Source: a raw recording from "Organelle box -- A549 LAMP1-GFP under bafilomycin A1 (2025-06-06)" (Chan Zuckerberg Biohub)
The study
Live A549 human lung adenocarcinoma cells, endogenously GFP-tagged at LAMP1 (a lysosome marker), were given bafilomycin A1 (5 or 50 nM), which blocks lysosomal acidification, or the vehicle DMSO, and imaged four times on a spinning-disk confocal starting about 3 h or 20 h after treatment. Each of the six conditions has nine fields from one well; fields of one well may overlap and are not independent replicates.

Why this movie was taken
It is one field of the vehicle control, well 01: uninfected cells given DMSO 20 h before the first frame. Nobody chose it for what it shows. Top left: LAMP1-GFP, the archive's maximum projection, which may not span the whole cell depth. Top right: brightfield, one plane. Bottom left: nuclear stain. Bottom right: merge, GFP green and nuclei magenta. There are only 4 frames, at 20, 21.65, 22.65 and 23.65 h after treatment, so events between frames are unseen. Scale 0.349 µm per pixel. Fluorescence has fixed contrast and gamma 0.7; the brightest parts can saturate. Bleaching, drift and focus are not corrected.

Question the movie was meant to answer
Without bafilomycin, how do the LAMP1-GFP signal, the nuclei and the cells' shape and attachment look, and does any of this change over the four frames?

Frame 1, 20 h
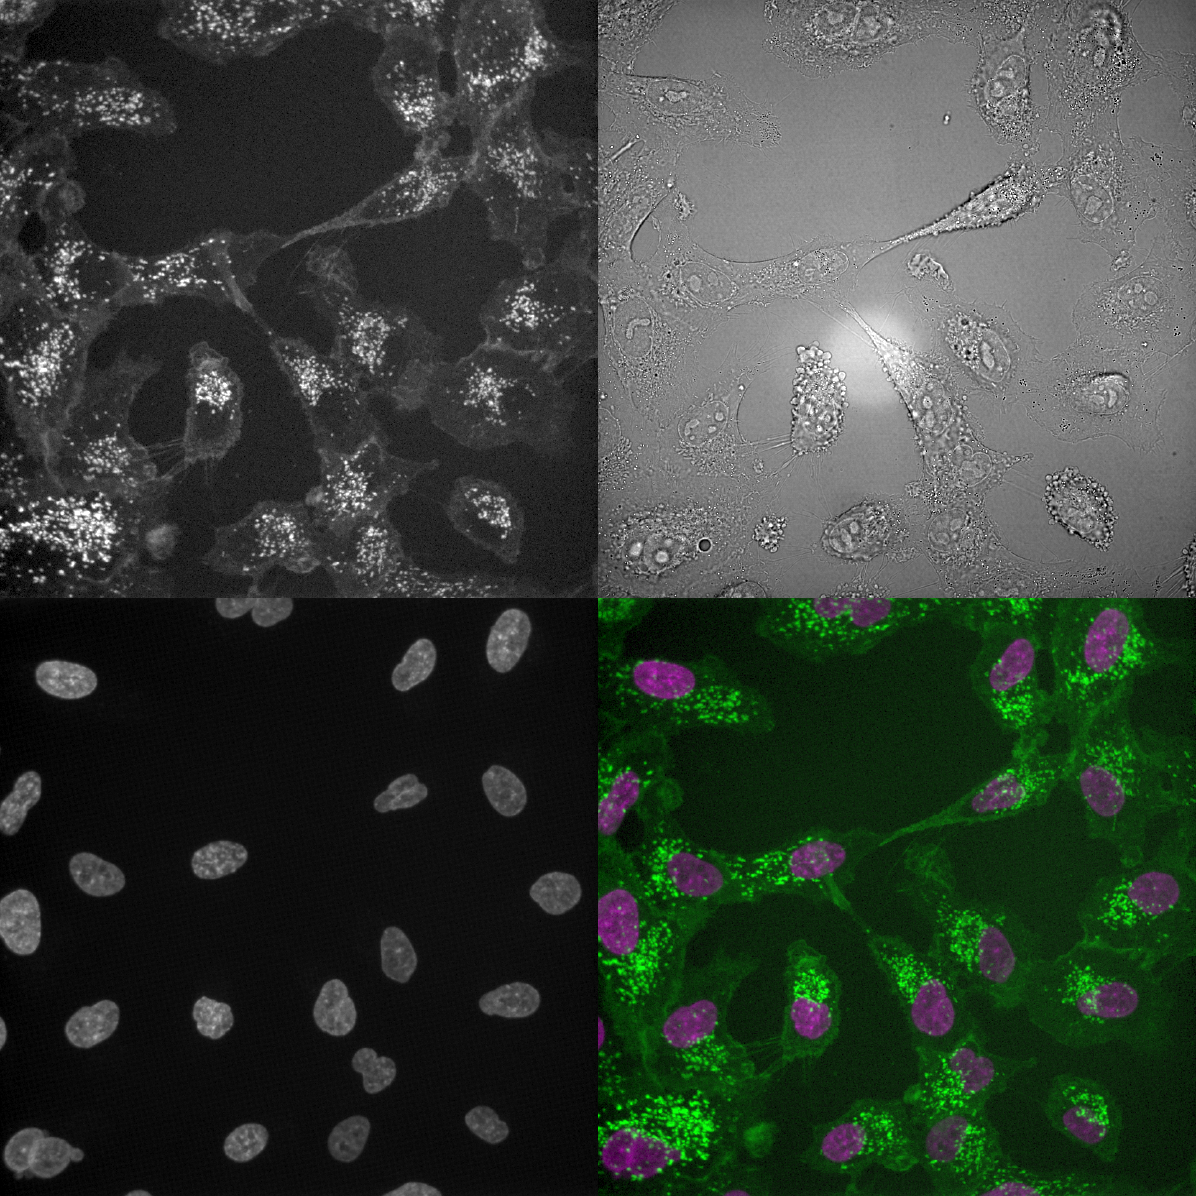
Lysosomes in these A549 cells are the degradative end of the endocytic and autophagic pathways. The V-ATPase pumps protons into them so their hydrolases can work, and bafilomycin blocks that pump. These cells received only DMSO, so they provide the baseline. LAMP1 sits in late endosome and lysosome membranes, so its GFP tag reports where those organelles are and how much LAMP1 they carry, not their pH.

At 20 h the LAMP1 compartments are many small, separate puncta, mostly gathered beside one face of the nucleus. That fits dynein-driven transport toward the microtubule-organizing centre, which is not labelled here. In some cells they scatter farther out, and a large cell at the lower left is much brighter than its neighbours. Faint LAMP1 outlines the cell bodies and processes, probably a small plasma-membrane pool.

Most cells are flat and attached, with open substrate between them and long processes linking some. The control is not uniformly healthy-looking: a few cells are compact and blebbed, one held by thin retraction fibres, and two small bodies without nuclei, one blebbed and one crumpled, are probably cell fragments. Most nuclei are smooth ovals, but several are notched or lobed. The bright lower-left cell has a multilobed nucleus, or two overlapping nuclei, with small buds. No condensed mitotic chromosomes are evident.

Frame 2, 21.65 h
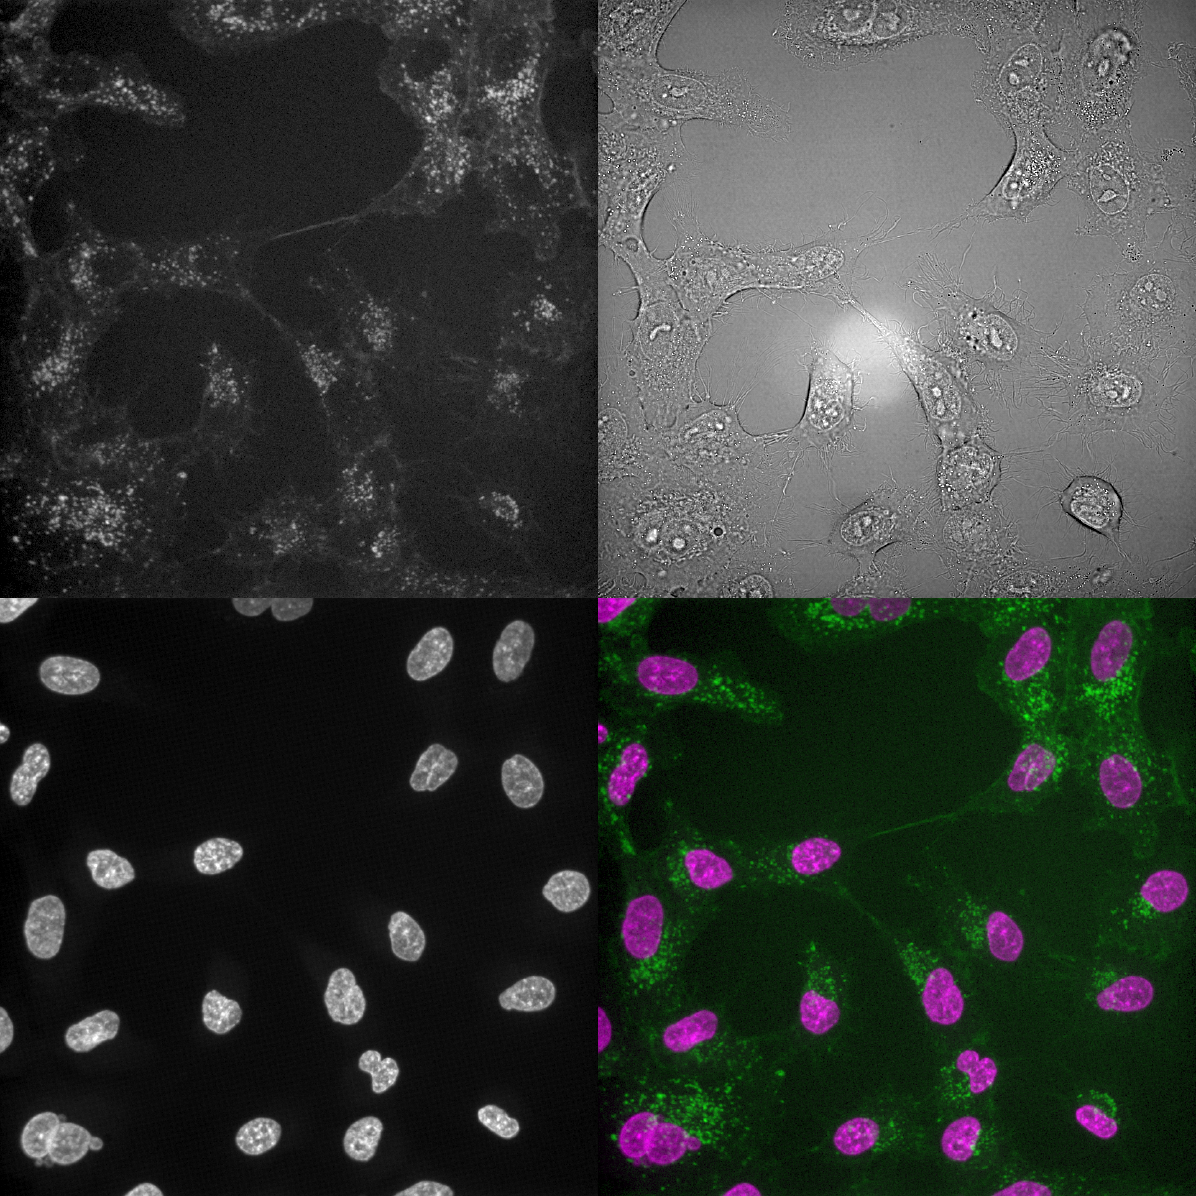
Even without bafilomycin, many of these cells pull in their edges over the 1.65 h. On the right, broad lamellae have given way to smaller bodies fringed with fine fibres, probably retraction fibres left where the edges stayed anchored. The long cell at upper centre has shortened toward its neighbours, its nucleus rounding up as a thin LAMP1-positive tether trails behind. Actomyosin contraction and weakened adhesion could drive this; stress from imaging is a possible cause.

The two prominently blebbed nucleated cells now have smooth outlines, so their blebbing was probably reversible rather than terminal. The two bodies without nuclei are gone, having detached or drifted away.

LAMP1-GFP dims in nearly every cell, but its puncta stay separate and mostly juxtanuclear. The loss is uneven: puncta keep about two-thirds of their contrast in the upper part, but only about 40% in the lower part, which neighbouring imaged fields also cover and where most cells are still attached. Bleaching from repeated exposure explains that pattern best, so it does not show lysosome loss. The nuclei stain brighter, about twofold in the lower part, and look more textured. Their outlines have not shrunk, so dye uptake fits better than compaction; one lobed nucleus is more deeply cleft.

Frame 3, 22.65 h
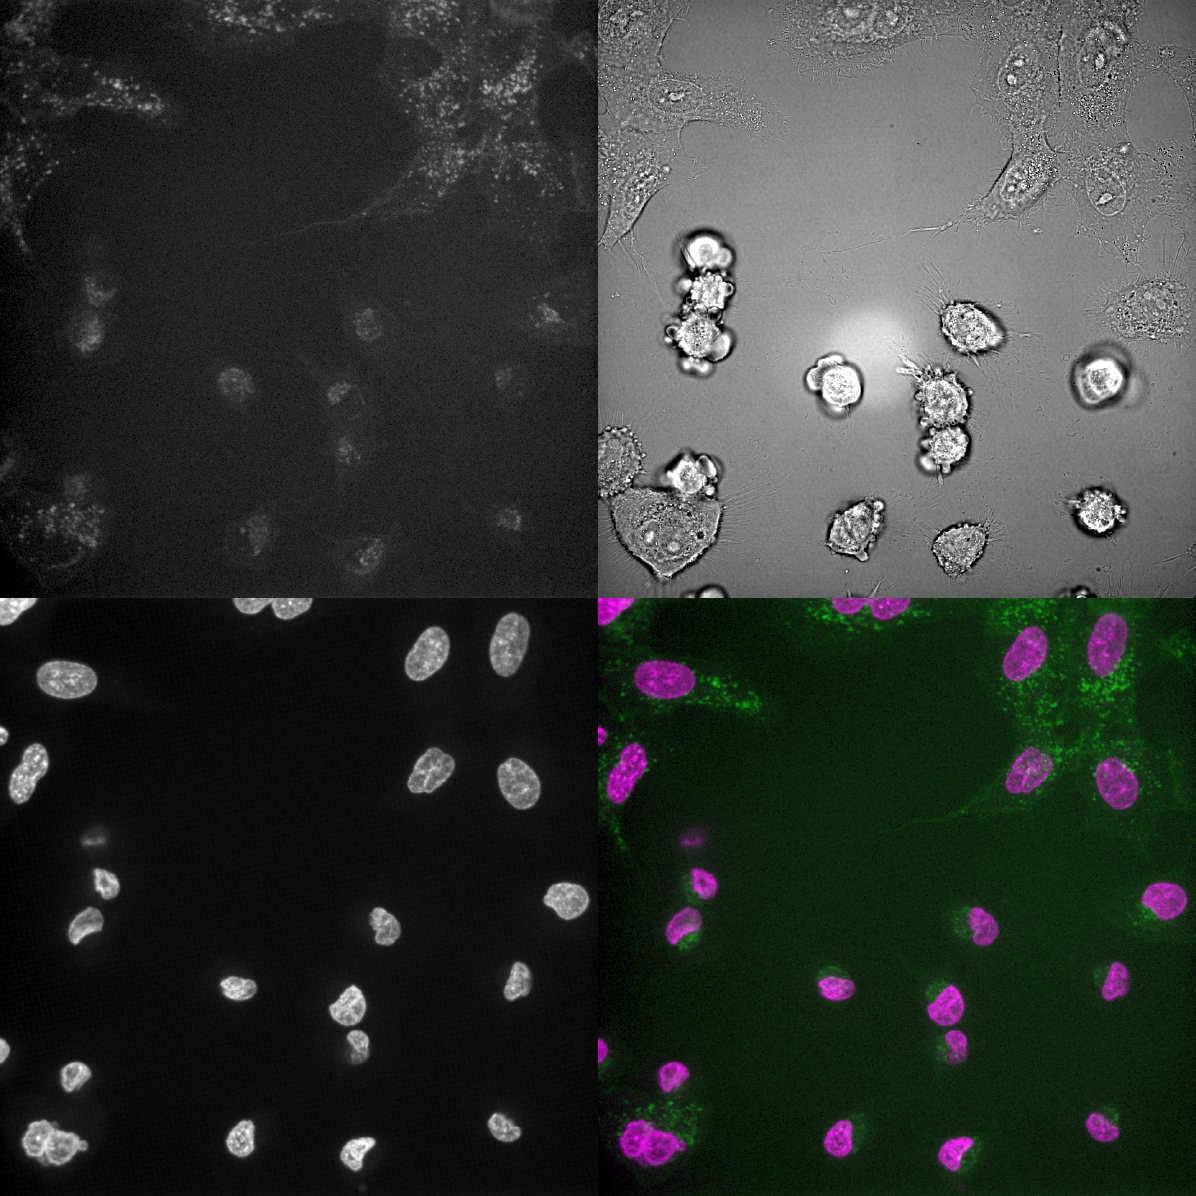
Roughly the lower two-thirds of this vehicle field has lost its spread shape within an hour: most cells there have rounded up, many blebbing and fringed with retraction fibres. Three linked cells at left have pulled together into a short column, one nucleus now blurred, probably because that cell has lifted off. Cortical actomyosin contraction outpacing adhesion would explain this; in HeLa cells, partial loss of adhesion is enough to trigger such rounding and leaves retraction fibres (PMC10165398). The smooth outlines at 21.65 h were only a lull.

The rounded cells' nuclei are smaller in outline, from a median of about 210 to 130 µm², and many are dented into crescents with LAMP1 compartments packed alongside, often in the hollow. Lost spreading tension could do this. No nuclei are clearly fragmented, so apoptosis is possible but unproven; the widespread dented nuclei do not suggest mitotic rounding.

Cells along the top stay flat with separate puncta and nuclei of unchanged size. The rounded region nearly matches the part that neighbouring imaged fields also cover. In one of those fields, cells outside the known overlaps are still flat at this time. Accumulated light damage is therefore the leading explanation, though position and dose were not varied independently. The dim, blurred LAMP1 of rounded cells probably reflects bleaching, height and focus more than lysosome loss.

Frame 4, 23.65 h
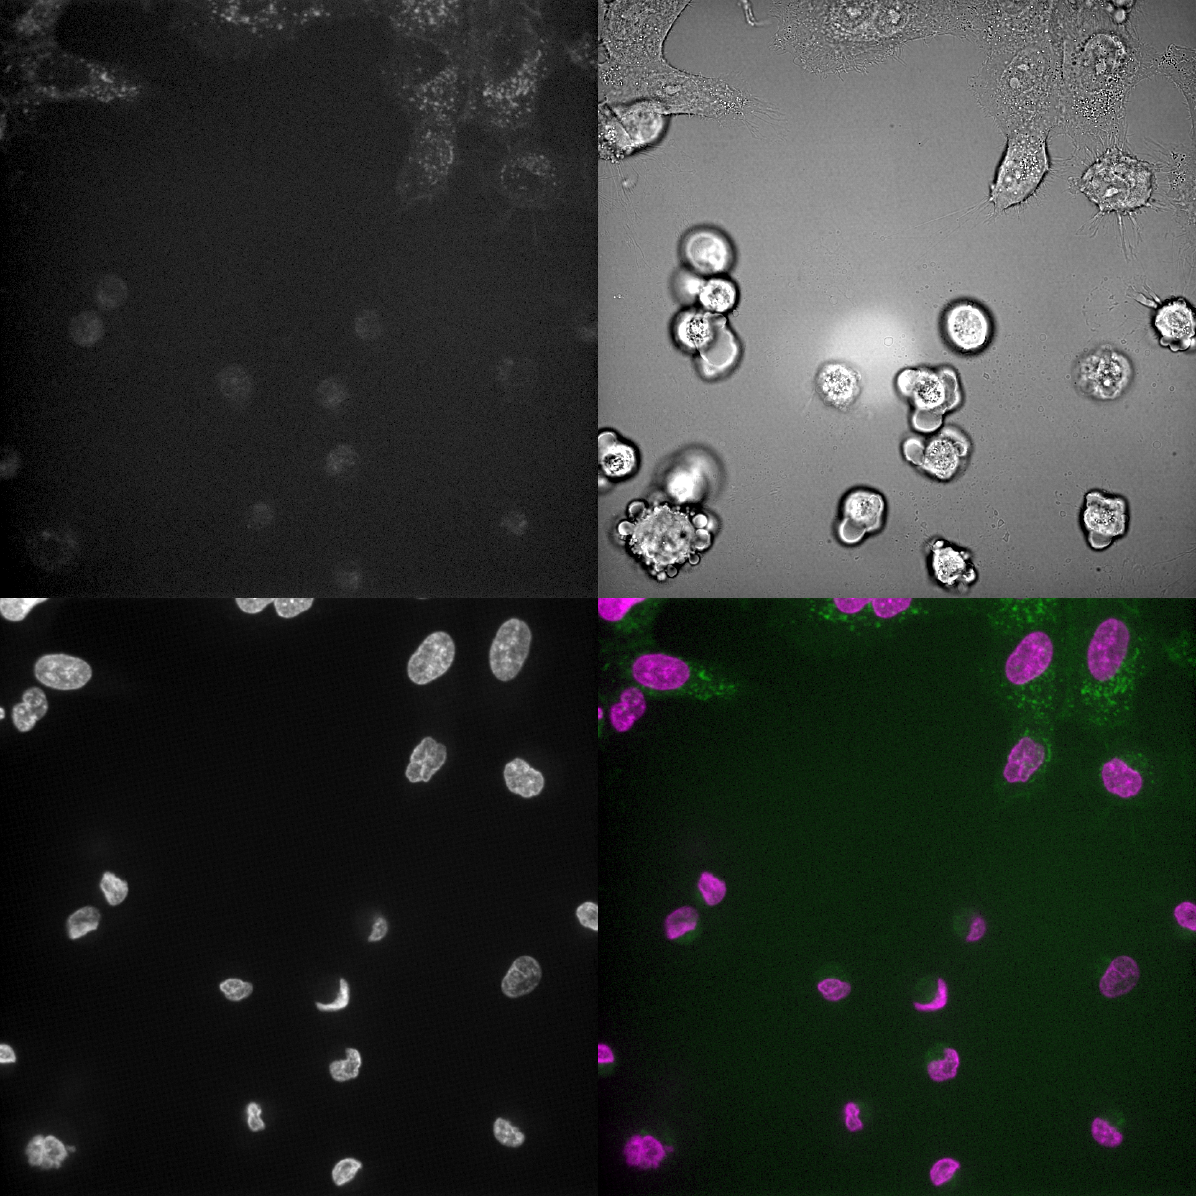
Detachment advances into cells that had held on, so the regional difference is partly one of timing. The large multilobed cell at lower left has rounded and blebbed, crumpling its nucleus. At the left edge a spread cell has drawn up against its flat neighbour, its nucleus shifting with it. At upper right one cell has drawn in to a spiky margin with a wrinkled nucleus, while its neighbour has lost its long tether. Only the topmost cells remain broadly flat.

Cells that rounded earlier have mostly lost their retraction fibres and carry fewer, larger blebs or smooth outlines, consistent with failing adhesion and cortex-membrane attachment. Two nuclei have left focus, probably as their cells lifted off. One nucleus is now a thin, bright crescent around the LAMP1 haze, from compression or chromatin condensation. Another, at right, has grown from about 125 to 165 µm² in outline while its stain paled by nearly half, inside a low-contrast, granular cell. That suggests swelling or lysis, though re-flattening is possible. A second rounded cell, near the centre, has also lost its blebs and much of its contrast, but its nucleus stays small. Apoptosis remains unproven.

LAMP1 is mostly faint haze in rounded cells, but puncta persist in flat ones, at roughly a third of their 20 h contrast. Height, focus and bleaching prevent reading this as lysosome loss.

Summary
Lysosomes receive endocytic and autophagic cargo, and microtubule motors set their position. Actomyosin tension balanced by adhesion keeps the cells flat. At 20 h most cells were spread, with separate, mostly juxtanuclear LAMP1 puncta and largely smooth oval nuclei; a few cells were already compact and blebbed. By 21.65 h many cells had drawn in their edges and left probable retraction fibres, the two prominently blebbed nucleated cells had smoothed, LAMP1-GFP had dimmed, most in the lower part, and nuclei stained brighter without shrinking. By 22.65 h most cells in the lower two-thirds had rounded, many blebbing, with smaller, dented nuclei beside packed LAMP1. By 23.65 h the large multilobed cell had rounded too, upper cells were retracting, and only the topmost stayed broadly flat with puncta. Contraction outpacing adhesion probably explains the rounding. Accumulated imaging light is its most likely trigger, because the rounded region nearly matches where neighbouring fields overlap this one. Death is possible, but no marker here tests it.

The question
The movie answers this partly. The 20 h frame is the best baseline: discrete, mostly perinuclear LAMP1 puncta, mostly smooth nuclei and largely spread cells, though not uniformly healthy ones. The system then changes greatly. LAMP1-GFP punctum contrast falls by 21.65 h to about 40% in the overlapped part and about two-thirds above it while most cells are still attached, and becomes haze in rounded cells by 23.65 h; bleaching, focus and cell height prevent reading this as lysosome loss. Rounding and nuclear denting are clear at 22.65 and 23.65 h. Bafilomycin cannot be the cause here, so similar late changes in treated wells should not be credited to it without controls matched for field overlap. The whole well did not behave this way: another DMSO field of it stayed mostly flat through 23.65 h, as did a field given DMSO for 3 h in another well. That makes DMSO alone an unlikely cause, but no unimaged or DMSO-free cells are available to exclude it.

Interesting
1. Rounding is regional and follows field overlap. At 22.65 h, 8 of 10 measured nuclei in the part shared with one neighbouring field had shrunk below 150 µm²; in another neighbouring field, none of 12 outside the known overlaps had. GFP also faded faster in the overlap, as extra light would predict, and short-wavelength light can make other cell lines detach and die (PMC4611486). The match is strong but not exact, since cells beyond the known overlaps also round later, and local culture conditions are not excluded. Compare non-overlapping fields, lower light doses and wells without nuclear dye.

2. Nuclei dent as cells round, often with LAMP1 compartments in the hollow. Lost spreading tension may let the crowded organelle cluster press into a slack nucleus. The association is fairly clear, causation uncertain. Image lamin, centrosomes and LAMP1 in 3D during gentle detachment, with and without microtubule depolymerization.

3. One rounded cell at right has a nucleus of about 125 µm² at 22.65 h, but a larger, paler one of about 165 µm² within a low-contrast, granular body at 23.65 h. Membrane failure and swelling could explain this. Confidence is low: it is one cell, identity is inferred from position, and re-flattening is possible. Use faster imaging with a membrane-impermeant dye, annexin V and a caspase reporter.

